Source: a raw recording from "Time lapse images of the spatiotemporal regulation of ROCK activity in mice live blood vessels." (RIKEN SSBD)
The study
Subcutaneous arterioles of living mice were imaged by two-photon microscopy before and after focal laser ablation. Mice expressed FRET biosensors for ROCK, ERK or PKA, or a calcium sensor in smooth muscle; some were given fasudil, hexamethonium, atropine or PBS.

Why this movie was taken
It is one of several ROCK-sensor recordings with hexamethonium (ganglionic nicotinic receptor blocker; dose unknown, presumably given beforehand), alongside other drug and control recordings. Top: total sensor fluorescence (grey; structure, not activity). Bottom: FRET/CFP ratio relative to baseline, blue 0.8, green 1.05, red 1.3 (higher = more ROCK activity), dimmed where signal is weak, grey where a detector saturated. Each panel is one optical plane, 145 x 36 µm. 37 frames, 5.01 s apart, 0 to 181 s. Frames 1-10 are baseline; 11-12 are black (no images); imaging resumes at frame 13 (61 s). Ablation is inferred to fall in this pause and was not filmed; the saved target is 49% across, 74% down each panel. The sensor is not specific to smooth muscle. Ratios are uncalibrated, unreliable in burned tissue and flowing blood, and can shift with focus; motion is uncorrected.

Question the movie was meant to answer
With hexamethonium, do the arteriole's shape and ROCK sensor ratio differ before and after focal laser ablation, and if so where and when?

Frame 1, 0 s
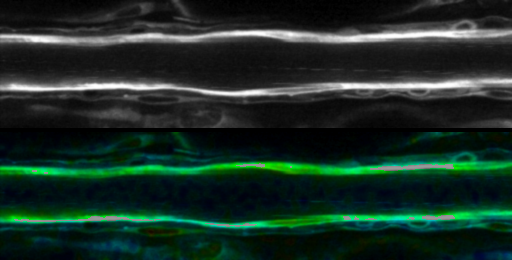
This is a small arteriole cut lengthwise, its lumen only about 12 µm across between two intensely sensor-expressing walls. Each wall should comprise a thin endothelium wrapped by smooth muscle, though the sensor labels both and this plane does not separate them. Outside lie thin sheaths and ring-shaped profiles, probably adventitial or perivascular cells with sensor excluded from their nuclei.

Smooth muscle sets vessel calibre: calcium activates myosin light-chain kinase, while RhoA-ROCK inhibits myosin phosphatase, so contraction is sustained at a given calcium level. Sympathetic nerves normally drive part of this tone. Hexamethonium blocks transmission in autonomic ganglia, which should remove reflex drive but spare local signals such as stretch, endothelial factors, platelet products and direct muscle injury. The coming ablation, aimed at one wall near mid-length, asks whether constriction and ROCK activation still occur, and whether they spread.

At present the vessel is open and uninjured. Calibre is fairly even, with gentle undulations but no focal constriction, and faint axial streaks in the lumen probably reflect moving blood. The wall ratio sits near or slightly below its reference with no consistent hot spot, so ROCK activity is at resting level, not absent. The brightest wall stretches are saturated and give no activity reading.

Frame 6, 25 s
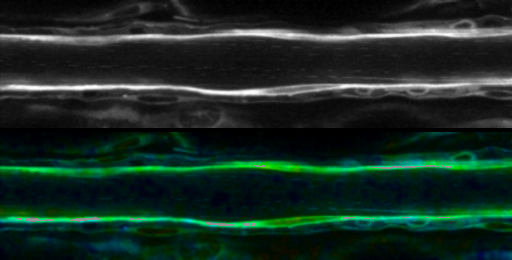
The arteriole holds a steady resting state: blood keeps flowing, calibre stays near 12-13 µm, and neither wall develops a focal constriction or a sustained rise in the ROCK sensor ratio. Short axial streaks change position in every image and become more numerous from 15 s, probably fast-moving sensor-containing platelets or other blood cells smeared by the scan. Each cell leaves a row of dashes stepping the same way in successive scan lines, so if lines were taken in the usual order blood runs past the target toward the spindle-shaped profile described below. That side is then probably downstream, though absolute speed is not measured.

The walls look thinner at 10 s, thicker again at 15-20 s, and thin at 25 s. Such reversals more likely reflect pulse, breathing or a slight focus shift than smooth muscle relaxing, and set the noise against which a post-injury change must be judged.

Beside the planned target, on this probable downstream side, the wall keeps a spindle-shaped profile with a dimmer centre, possibly an endothelial cell whose nucleus excludes the sensor, since arteriolar smooth muscle usually runs circumferentially. Its slightly higher ratio was already present at 0 s, so it is not a response. Steady tone is compatible with ganglionic block but does not show that the block works.

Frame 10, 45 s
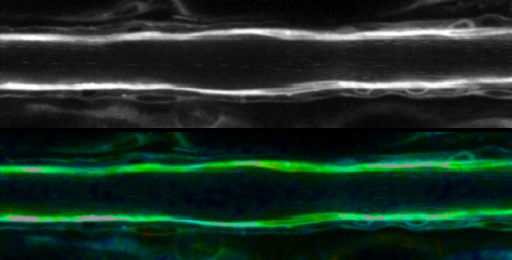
The arteriole reaches the end of its baseline open, perfused and without a focal response. Axial streaks in the lumen still change position from image to image, so blood keeps moving, and the wall at the planned target, next to the tapered end of the spindle-shaped profile, remains continuous.

Both walls look thicker at 45 s, mainly toward the two ends of the segment, and their inner edges encroach slightly on the lumen. Weak smooth muscle contraction could do this, but the wall midlines and the ring-shaped perivascular cells barely move, and the ratio does not rise with it. A small focus shift that cuts the curved wall more obliquely is likelier, and the spindle's blurred outline and slightly lower ratio fit that. Saturation also spreads here, hiding ROCK activity in those stretches.

Resting ROCK activity therefore appears steady where readable. A convincing injury response must exceed this wobble, persist, and relate in place to the target.

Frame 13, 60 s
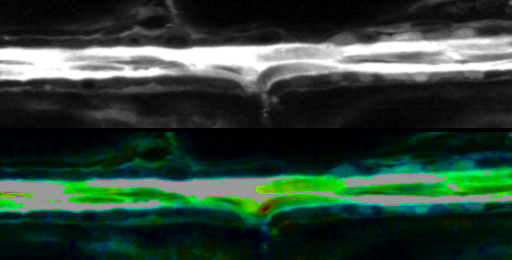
The injured arteriole has contracted hard along the whole visible segment. Since 45 s its outer width has fallen from roughly 17 to 9-10 µm, and the lumen is reduced to thin dark slits between thickened walls. Blood streaks can no longer be made out, so flow is probably much reduced. An off-centre plane could exaggerate this, but not easily explain the funnel at the target, where the injured wall stays drawn outward above a trail of fragments, as if tethered to damaged tissue while the rest pulls inward.

Rapid calcium entry and local signals from damaged cells probably drive the contraction, with ROCK helping to sustain it. It occurs despite hexamethonium, which favours a local origin if the block works. The pause hides how it spread.

The ROCK ratio is slightly raised in some readable wall and highest beside the funnel, but burned tissue is unreliable there, and compacted, bright wall saturates much of the rest.

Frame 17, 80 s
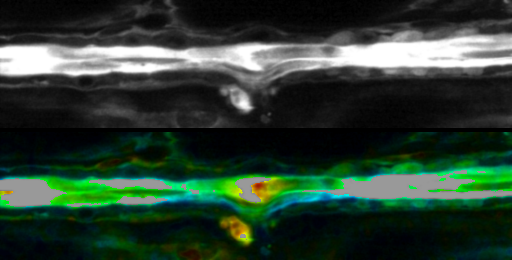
The contracted arteriole tightens further while the damaged site remodels. On both sides next to the wound, outer width falls from about 8 to 6 µm between 60 and 80 s, so the smooth muscle was still shortening when imaging resumed. Lumen slits on the spindle-bearing side close almost completely, and no blood streaks return. The sharp funnel slackens into a shallow curve by 70-80 s, so the tether is probably giving way.

At 65 s sensor-bright material fills the funnel tip as round bodies appear just outside it; the tip then clears while the bodies grow into a cluster 6-8 µm across. They may be membrane blebs from an injured cell, or platelets or other blood cells that have escaped. The timing favours material leaving through a breach, but no connection is visible in this plane.

ROCK-sensor ratio rises in the cluster and in the inner tissue opposite the funnel, fitting ROCK-driven blebbing and local contraction, or platelet activation. Damage and movement could also shift it. The funnel's early ratio peak fades, and the injured wall beside it falls below baseline, perhaps from sensor loss or altered focus rather than ROCK inactivation. Strong constriction thus deepens without a uniform readable ratio rise.

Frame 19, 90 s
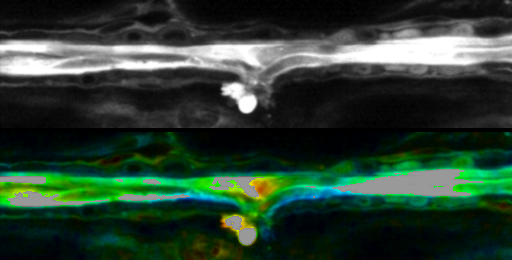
The arteriole stays constricted while the wound's outer side becomes active again. Within 5 s a smooth sphere about 5 µm across appears beside the rough cluster, and by 90 s the bright bodies together cover about twice their 80 s area. A single mouse platelet would be too small, so the sphere is more likely a large bleb, a rounding injured cell or an escaped leukocyte; aggregated platelets could still form the rough part. Both now largely saturate, though readable rims keep a high ROCK ratio.

The injured wall dips steeply outward again, so my suggestion that its tether was giving way looks premature. Its two limbs converge on hazy material near the cluster, and a narrow raised-ratio track leads there from the inner tissue. This could be material leaving or plugging a breach, but no passage is seen.

The wall limbs remain below baseline. At the far end of the probable upstream side a slit reopens and outer width grows by 1-2 µm, and the injured-side wall there begins to read above its baseline (about 1.08 against 1.00-1.04), an uncertain rise beside saturated wall. The spindle-bearing side is still tightening, to about 5-6 µm beside the wound. Local relaxation has begun at one end, not general recovery.

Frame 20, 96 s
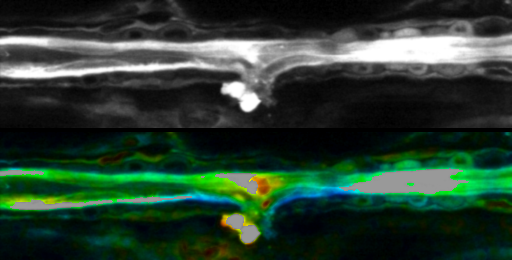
The arteriole begins to reopen on one side of the wound while the other side stays clamped. The side that opens lies across the wound from the spindle-shaped cell and is probably upstream. Its slits join into a continuous lumen, about 4-5 µm across at the far end and tapering toward the funnel, as outer width there grows from roughly 10 to 12 µm. Both walls move apart while the perivascular sheaths largely stay put, which favours real widening over sideways drift. Newly sharp rings in perivascular cells elsewhere suggest that focus also shifted and may exaggerate it.

Smooth muscle may be yielding to blood pressure, with blood refilling up to the constricted wound; one small bright mark in the lumen could be a blood cell, but does not establish flow. Readable wall there shows no ROCK-ratio fall, and the far injured-side wall reads about 8-10% above baseline, so widening need not reflect ROCK switching off.

At the wound, the funnel persists and raised ratio remains opposite it, with a small hot spot in the track. The outer sphere becomes angular against its neighbour, suggesting a deformable body.

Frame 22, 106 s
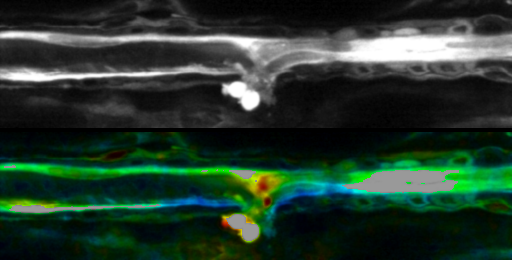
The arteriole now reopens fully up to the wound on its probable upstream side, while the spindle-bearing segment beyond stays clamped. On the open side, both walls thin and separate over 10 s. The lumen widens from at most 5 to about 7-8 µm and loses its taper, ending bluntly at the injury. Smooth muscle is probably yielding as blood pressure distends this side, which fits the flow direction suggested by the resting streaks; no streaks show through-flow now. Beyond the wound, the wall stays about 7-8 µm wide with little lumen, and the scalloped perivascular sheath may be slack around it.

Tissue between the two segments keeps a high ROCK ratio, now in two distinct spots, and probably blocks the lumen. It could be contracted wall or activated platelets, but damage could also shift the ratio. A small flap beside the funnel may be torn wall.

The readable wall opposite the injured side stays near its reference as it widens, and the far injured-side wall stays somewhat above it, so relaxation again occurs without a clear ROCK fall. The injured wall near the wound drops further, and the outer bodies persist without obvious growth, giving no sign of fresh leakage.

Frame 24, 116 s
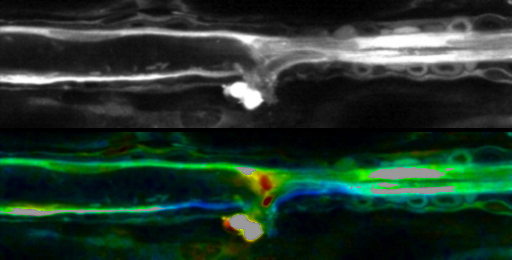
The arteriole's open side dilates almost to its resting calibre, while the clamped side first starts to loosen. In 10 s, the probable upstream lumen widens from about 7-8 to 10-11 µm and still ends blindly at the wound. Its readable wall away from the injury stays near reference or slightly above, so ROCK again does not visibly fall as the smooth muscle yields.

Small bodies, probably platelets or other blood cells, now appear in this lumen, mostly along the injured-side wall. They change position but look compact or hooked rather than drawn into the long baseline streaks, so blood there is probably slow, eddying or oscillating behind a blockage.

Beyond the wound, along the spindle-bearing segment, a thin slit separates the walls by 116 s and outer width grows by roughly 1 µm; sharper perivascular rings mean that refocusing may contribute. The wound tissue between keeps both high-ratio spots, and the injured wall next to it stays 10-15% below the reference ratio, an uncertain reading in damaged tissue. The outer sphere loses its roundness against its neighbour without growing, again suggesting a deformable body rather than continuing leakage.

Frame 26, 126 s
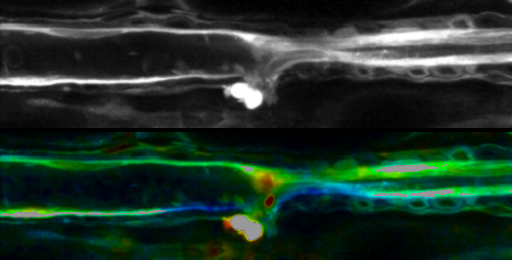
The arteriole's second, spindle-bearing segment now lets go too, so the tight closure shrinks from a whole half of the vessel to a neck roughly 20-25 µm long at and just beyond the wound. Between 116 and 126 s its thin slit becomes a lumen about 3 µm wide that tapers toward the neck, and outer width grows from roughly 8 to 9 µm. The perivascular rings flatten between the advancing wall and a nearly stationary sheath, which favours real widening over refocusing. Smooth muscle here is probably yielding about 25 s after the other side. A small bright body stays put near the tapered end, perhaps a trapped platelet.

The probable upstream segment gains another 1-2 µm and reaches resting calibre. Its blood bodies remain compact, so brisk flow has not visibly returned.

Saturation recedes in the loosening wall. There the readable ratio of the wall opposite the injured side climbs slightly, to about 1.05, as the muscle yields, again the reverse of what ROCK switching off would give. At the wound, the spot nearer the opposite wall weakens while the deeper one persists: local ROCK activity may be subsiding, or tissue has moved. The injured wall stays low.

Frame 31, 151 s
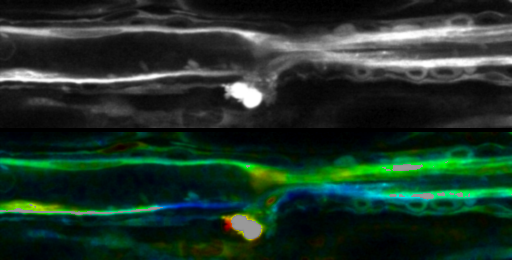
The arteriole stays divided: the probable upstream segment holds near resting calibre behind a neck that is still shut, and recovery stalls. From 141 to 151 s the upstream lumen narrows by 1-2 µm, and the spindle-bearing lumen beyond the neck stops widening. A passing fall in pressure or a brief return of muscle tone could do this; refocusing may contribute.

A ring 5-6 µm across, probably a leukocyte whose nucleus excludes the sensor, drifts about 9 µm toward the wound from 126 to 141 s, then retreats about 11 µm, past its starting point. The retreat coincides with the narrowing, so the shrinking blind pocket probably pushes blood back out, strengthening the case for nearly stagnant blood. Near the wound, one small body along the injured-side wall barely moves from 141 s, perhaps an adhering platelet.

Beyond the neck, a fine slit reaches closer to the wound by 151 s, hinting at local yielding, but refocusing could reveal it and no through-flow is visible.

The ROCK ratio opposite the funnel gradually weakens while the neck stays shut, so its closure does not track this signal; a plug or passive tissue collapse may help hold it. The deeper spot flickers without a clear trend. The injured wall stays low, and the outer bodies do not grow.

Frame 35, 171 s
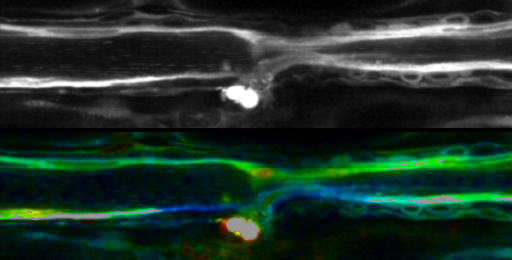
The arteriole probably regains through-flow as the spindle-bearing segment yields again. At 156 s blood bodies in the probable upstream pocket begin to smear, while a haze, perhaps released blood cells, briefly fills the lumen just beyond the neck. Long oblique streaks follow at 161 s, then many short axial dashes at 171 s. Judged by how far cells advance between scan lines, blood in the pocket moves at roughly a quarter of its baseline speed at 161 s and over half at 171 s, in the baseline direction. Faint dashes also appear beyond the wound. The neck's channel is not resolved, so blood may pass outside this plane.

The second lumen widens from about 3-4 to 7 µm and perivascular rings flatten, supporting further relaxation helped by returning pressure; the upstream lumen also regains what it had just lost. Most bodies along the injured wall disappear as flow returns. A brighter round body with raised ratio arrives near the wound at 161 s and stays, dimming, probably a platelet or small aggregate that has just stuck.

ROCK ratio opposite the funnel contracts into a small hot spot rather than steadily fading, while the deeper spot weakens. Readable opposite wall beyond the neck stays slightly raised, and low ratio persists along the injured wall. The outer bodies do not grow, so renewed flow brings no visible leakage.

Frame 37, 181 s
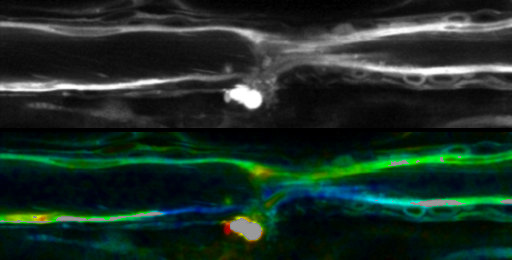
The arteriole keeps relaxing to the end of the movie, but the returned flow falters. The probable upstream lumen reaches roughly 14 µm at its far end, slightly above rest, and the spindle-bearing lumen beyond the neck widens to about 8-9 µm. Short axial dashes persist at 176 s, then vanish by 181 s, leaving a few oblique streaks along the injured side like those seen during acceleration. Cells now advance between scan lines about a tenth as far as at baseline, against roughly half at 176 s, so blood has slowed sharply and through-flow may be only intermittent. A round body about 2 µm wide now sits at the neck, perhaps a platelet plugging it, and pressure behind an obstruction could help distend the open side.

ROCK ratio stays raised opposite the funnel and in a thin deeper streak. The far end of the injured-side wall keeps the modest elevation it has shown since about 90 s, now with a small hotter spot that is unreliable beside saturation. Overall, ablation under hexamethonium caused segment-wide constriction, then staggered recovery around a persistent neck. The largest readable ROCK changes stayed near the wound; distant wall was unchanged or modestly raised as it widened, so relaxation did not track a fall, leaving ROCK's causal role unresolved.

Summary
Arteriolar smooth muscle sets calibre by balancing calcium-driven myosin phosphorylation against myosin phosphatase, which ROCK inhibits; sympathetic drive, blocked upstream by hexamethonium, adds to this. From 0 to 45 s the arteriole stayed open at about 12-13 µm, perfused and near its reference ROCK ratio. At the first image after the pause (about 60 s) the whole visible segment was clamped, with the injured wall drawn outward into a funnel; it tightened by another 1-3 µm by 80-90 s. Bright bodies collected outside it from 65 s and stopped growing by 96 s. By 96 s the side away from the spindle-shaped cell, probably upstream, was reopening, and it reached resting calibre by about 126 s. The spindle-bearing side first loosened around 116 s, held a clear lumen by 126 s and reached 8-9 µm by 181 s. A neck at the wound persisted. Blood was nearly stagnant in the open pocket, which shrank slightly at 141-151 s and pushed blood back. Streaks returned at 156-176 s, at over half of baseline speed by 171 s, then slowed to about a tenth. Smooth muscle probably contracted to locally generated signals and then yielded to pressure as these waned, while contracted wall, collapsed tissue or platelets kept the neck narrow.

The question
Partly answered. Shape clearly differs: compared with baseline (0-45 s), the arteriole is constricted along the whole segment from 60 s, recovers on the probable upstream side by 96-126 s and later on the other, and remains narrowed at the wound at 181 s. ROCK ratio differs mainly near the wound: it is raised at the funnel at 60 s, then opposite it and in the outer bodies from 65-80 s, while the injured wall falls below baseline from about 80 s onward. Distant readable wall is slightly raised in places at 60 s; later most is near reference, but the far injured-side wall reads about 1.1 from 90 s and the opposite wall beyond the neck about 1.05 from 126 s. Saturation at peak constriction, the unfilmed pause and damaged tissue leave vessel-wide ROCK activity unresolved. An untreated control, a PBS and another hexamethonium recording also constrict strongly, so the constriction is not peculiar to this drug; one recording cannot show what hexamethonium changed.

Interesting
1. The two sides relax about 20-30 s apart. The side that opens first lies upstream if scan lines ran in the usual order, so pressure behind the blocked neck probably distends it first, though the smooth muscle may also differ. The delay is clear, its cause uncertain. Imaging flow direction with a plasma dye, calcium, and repeated ablations at the same site in different vessels would test this.

2. The injured wall's ratio is raised beside the funnel at 60 s, then falls over roughly 20 µm on each side and stays low. This delay argues against laser bleaching alone, and a similar late fall beside the wound appears in the untreated control and the other hexamethonium vessel. One or a few injured cells may lose ROCK activity, or their sensor may fail. I am confident of the pattern, not its meaning. A phosphorylation-dead sensor, a membrane-integrity dye and endothelial markers could separate these.

3. ROCK may sustain constriction, but the ratio does not prove it. One vessel given the ROCK inhibitor fasudil also clamped, then reopened substantially within about 15 s of imaging resuming, much sooner than here, yet its wall still showed raised ratio. Either inhibition was partial or the ratio also reports something else. More vessels and the phosphorylation-dead sensor would tell.

4. Sensor-bright bodies persist outside the wound without visible growth after 96 s, even as streaks return. They could be blebbing cell, leukocyte or platelet material, perhaps helping to seal a breach. Identity and sealing are both guesses. Platelet and leukocyte labels, platelet depletion and a plasma dye would test them.

